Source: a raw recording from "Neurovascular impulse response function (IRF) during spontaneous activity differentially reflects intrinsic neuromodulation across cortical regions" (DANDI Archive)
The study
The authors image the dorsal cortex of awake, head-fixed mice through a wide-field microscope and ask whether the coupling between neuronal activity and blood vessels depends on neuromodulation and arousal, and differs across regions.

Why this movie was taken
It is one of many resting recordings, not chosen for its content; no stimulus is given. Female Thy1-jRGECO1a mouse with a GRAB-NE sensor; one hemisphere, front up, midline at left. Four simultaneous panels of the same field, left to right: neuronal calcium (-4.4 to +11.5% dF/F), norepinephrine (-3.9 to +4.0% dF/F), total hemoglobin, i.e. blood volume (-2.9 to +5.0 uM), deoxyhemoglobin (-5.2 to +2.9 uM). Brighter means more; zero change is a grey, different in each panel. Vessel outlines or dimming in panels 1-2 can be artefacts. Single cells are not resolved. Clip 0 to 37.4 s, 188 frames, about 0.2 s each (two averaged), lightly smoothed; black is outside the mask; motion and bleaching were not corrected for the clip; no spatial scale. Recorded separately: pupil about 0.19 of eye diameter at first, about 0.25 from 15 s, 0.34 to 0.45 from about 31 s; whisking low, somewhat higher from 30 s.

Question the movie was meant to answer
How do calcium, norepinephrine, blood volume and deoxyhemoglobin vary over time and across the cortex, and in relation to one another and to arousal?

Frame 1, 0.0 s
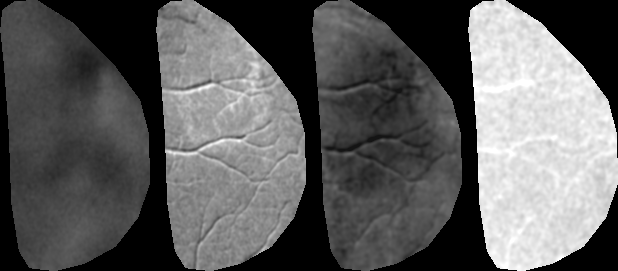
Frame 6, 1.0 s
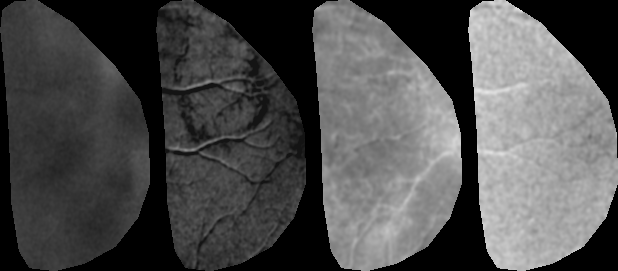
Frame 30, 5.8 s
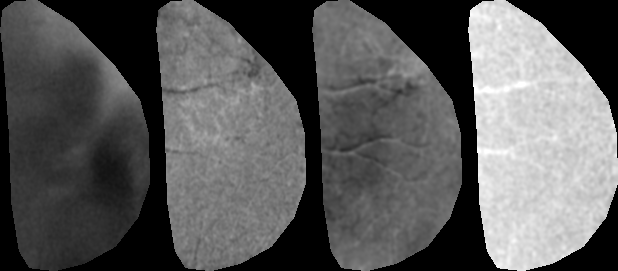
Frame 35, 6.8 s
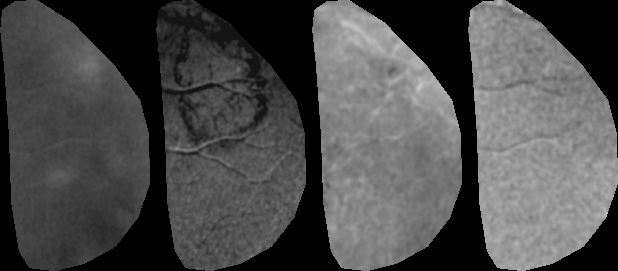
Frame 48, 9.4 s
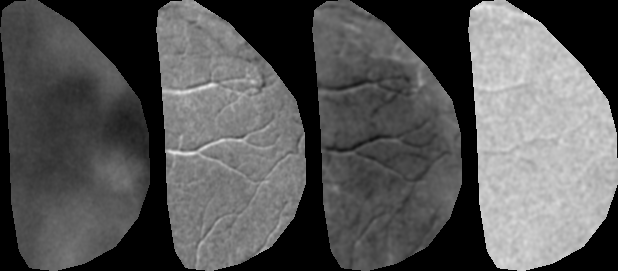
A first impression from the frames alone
Oxygenation fronts seem to travel down single veins, so tributaries clear before trunks and the anterior vein clears before the central one. Seen: at 1.0 s the central vein is still high in deoxyhemoglobin in its medial trunk while its lateral tributaries are already lower than tissue. At 6.4 s and 23.4 s only short medial trunk segments remain high. At 23.4 to 23.8 s the anterior vein is at or below tissue level while the central one is high or neutral, and the central vein also clears later at 25.6 s. Established: draining veins carry blood that left capillaries earlier, so a gap within one vein should reflect transit. Inference: each swing acts as a natural tracer bolus, so these veins could report transit time for separate catchments without a dye. The notes describe delayed washout, but not a front within one vessel or its possible use as a catchment flow meter.

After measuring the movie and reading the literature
Cortical veins lag tissue; no travelling front resolved
In resting mice, blood oxygen in the large surface veins rises and falls a few hundredths of a second after the neighbouring tissue, but the apparent front running down each vein is mostly what a fixed delay, seen more strongly in wider veins, and the tissue's own side-to-middle timing would produce.

Needed tests first. The first reader's own checks, raw 10 Hz kymographs after motion correction and comparison with dye or red-cell speed, could not be run. The test that could be run, delay against distance, came out against a front in this mouse.

Deoxyhemoglobin swings every 2-4 s over the hemisphere. Near zero crossings, vein trunks stay high when tributaries have cleared, read by the first reader as an oxygenation front moving down each vein.

The frames are real. At 1.0 s the central trunk is 0.33 uM above its flanks while branches are 0.10 below; at 23.6 s the anterior trunk is 0.47 below and the central 0.23 above. Off-vessel paths fluctuate by 0.08-0.11 uM. Trunks lag tributaries by 0.08-0.09 s on 21 of 21 edges for both pairs tested.

The front reading fails on three counts. Tissue beside the veins carries over half of that delay: lateral cortex leads medial in 6 of 6 movies. Along trunks the lag is flat and drops at branch points with vein contrast; between central trunk and upper-branch end nothing exceeds tissue (-0.003 s). And a null with one fixed vein delay, the measured tissue gradient and the measured contrast gives a mean slope of -0.107 s per 100 px, equal to the observed mean over 20 paths. The measurement can see a front: an injected transit of 0.1 s per 100 px steepens 20 of 20 simulated slopes, and every observed slope is shallower, though three only narrowly.

Results against this reading: about 0.035 s between trunk and branch survives tissue subtraction; in Thy1_280, 8 of 9 paths slightly exceed the null, equivalent to about 0.02-0.03 s per 100 px; tissue-subtracted slopes exceed it in 13 of 20. In Thy1_301, the finding's mouse, only 1 of 8 does. These are three mice with shared trunks.

What stands is narrower: trunks lag flanking tissue on 20 of 20 paths, by 0.005-0.085 s. Venous washout would explain this but is untested. Anterior before central holds for events at 23.4-25.6 s, not beyond tissue on average (p=0.378).

Could processing produce it? Frame averaging and smoothing blur timing and mix vein with tissue; that mixing is part of the proposed cause of the apparent front. Motion was not excluded directly, but the across-vein profile is mainly symmetric. The excerpt is short.

The nearest paper opened, PMC6756514, already uses deoxyhemoglobin fluctuations as a virtual tracer in human BOLD. New here is only the small lag in single mouse pial veins. The proposed flow meter is unsupported; the source paper was not found.

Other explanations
- True progressive transit along veins, too small to establish here (0.18). For: Thy1_280 results above; residual 0.035 s trunk-branch delay. Against: Thy1_301, the finding's own mouse, 1/8 paths steeper than null; its upper central vein has a reversed tissue-subtracted slope in both movies (+0.14, +0.06); 20/20 paths below an injected 0.1 s/100 px. Mixing of fresh inflow along a vein could hide a front, and the injection assumes delay linear in distance.
- Motion, edge or vessel-crosstalk artefact (0.04). For: PC2 10-12%, no working motion measure, no raw data. Against: symmetric profile, same sign on 20/20 trunks.
- Display clipping, two- or three-frame averaging or smoothing (0.03). These blur timing (0.2-0.3 s frames, 1.5 px) but act alike along a vein. Pixel mixing, partly made by smoothing, is part of the preferred explanation.
- Separate catchments with different transit times, anterior v central. For: events at 23.4-25.6 s. Against: average shared with tissue.

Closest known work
- PMC6756514 (opened, passages), Aso 2019: nearest. Same: spontaneous deoxyhemoglobin-dependent fluctuation treated as a 'virtual tracer', lag from arterial to venous side, relative velocity from phase differences between neighbouring vascular regions. Differs: human BOLD fMRI, below 0.12 Hz, voxels, lags of seconds. Left as new: the lag seen in single mouse pial veins by optical HbR, a few hundredths of a second, and the test that a front is not needed.
- PMC11931294 (opened, passages). Same: awake mouse optical imaging of midline draining veins. Differs: locomotion-evoked total hemoglobin; no along-vein oxygenation lag in the passages read.
- PMC11079274, PMC10213962 (abstracts only): deoxyhemoglobin as endogenous transit contrast, imposed hypoxia, human MRI.
- PMC9534563, PMC10406257 (abstracts only): systemic oscillation and lag mapping in human and monkey BOLD.

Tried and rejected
- Cubic-spline lags clustered artificially for weak signals; replaced by Fourier-shift lags.
- Half-crossing times had outliers; replaced by a least-squares shift per edge. Both gave trunk later.
- Following the lower central vein to the lateral edge gave an apparent 0.5 s excess delay; rejected because the lag sign flips abruptly where it meets a vessel leading tissue. That vessel was not identified.
- Tissue-subtracted lag alone: inflated or sign-changing for small vein contrast, so a null and injections were simulated.
- Motion from the norepinephrine panel: invalid, vessel contrast reverses.
- Not run or not possible: raw 10 Hz data, motion correction, dye bolus, red-cell speed, delay after 31 s (about 6 s only), physical scale.

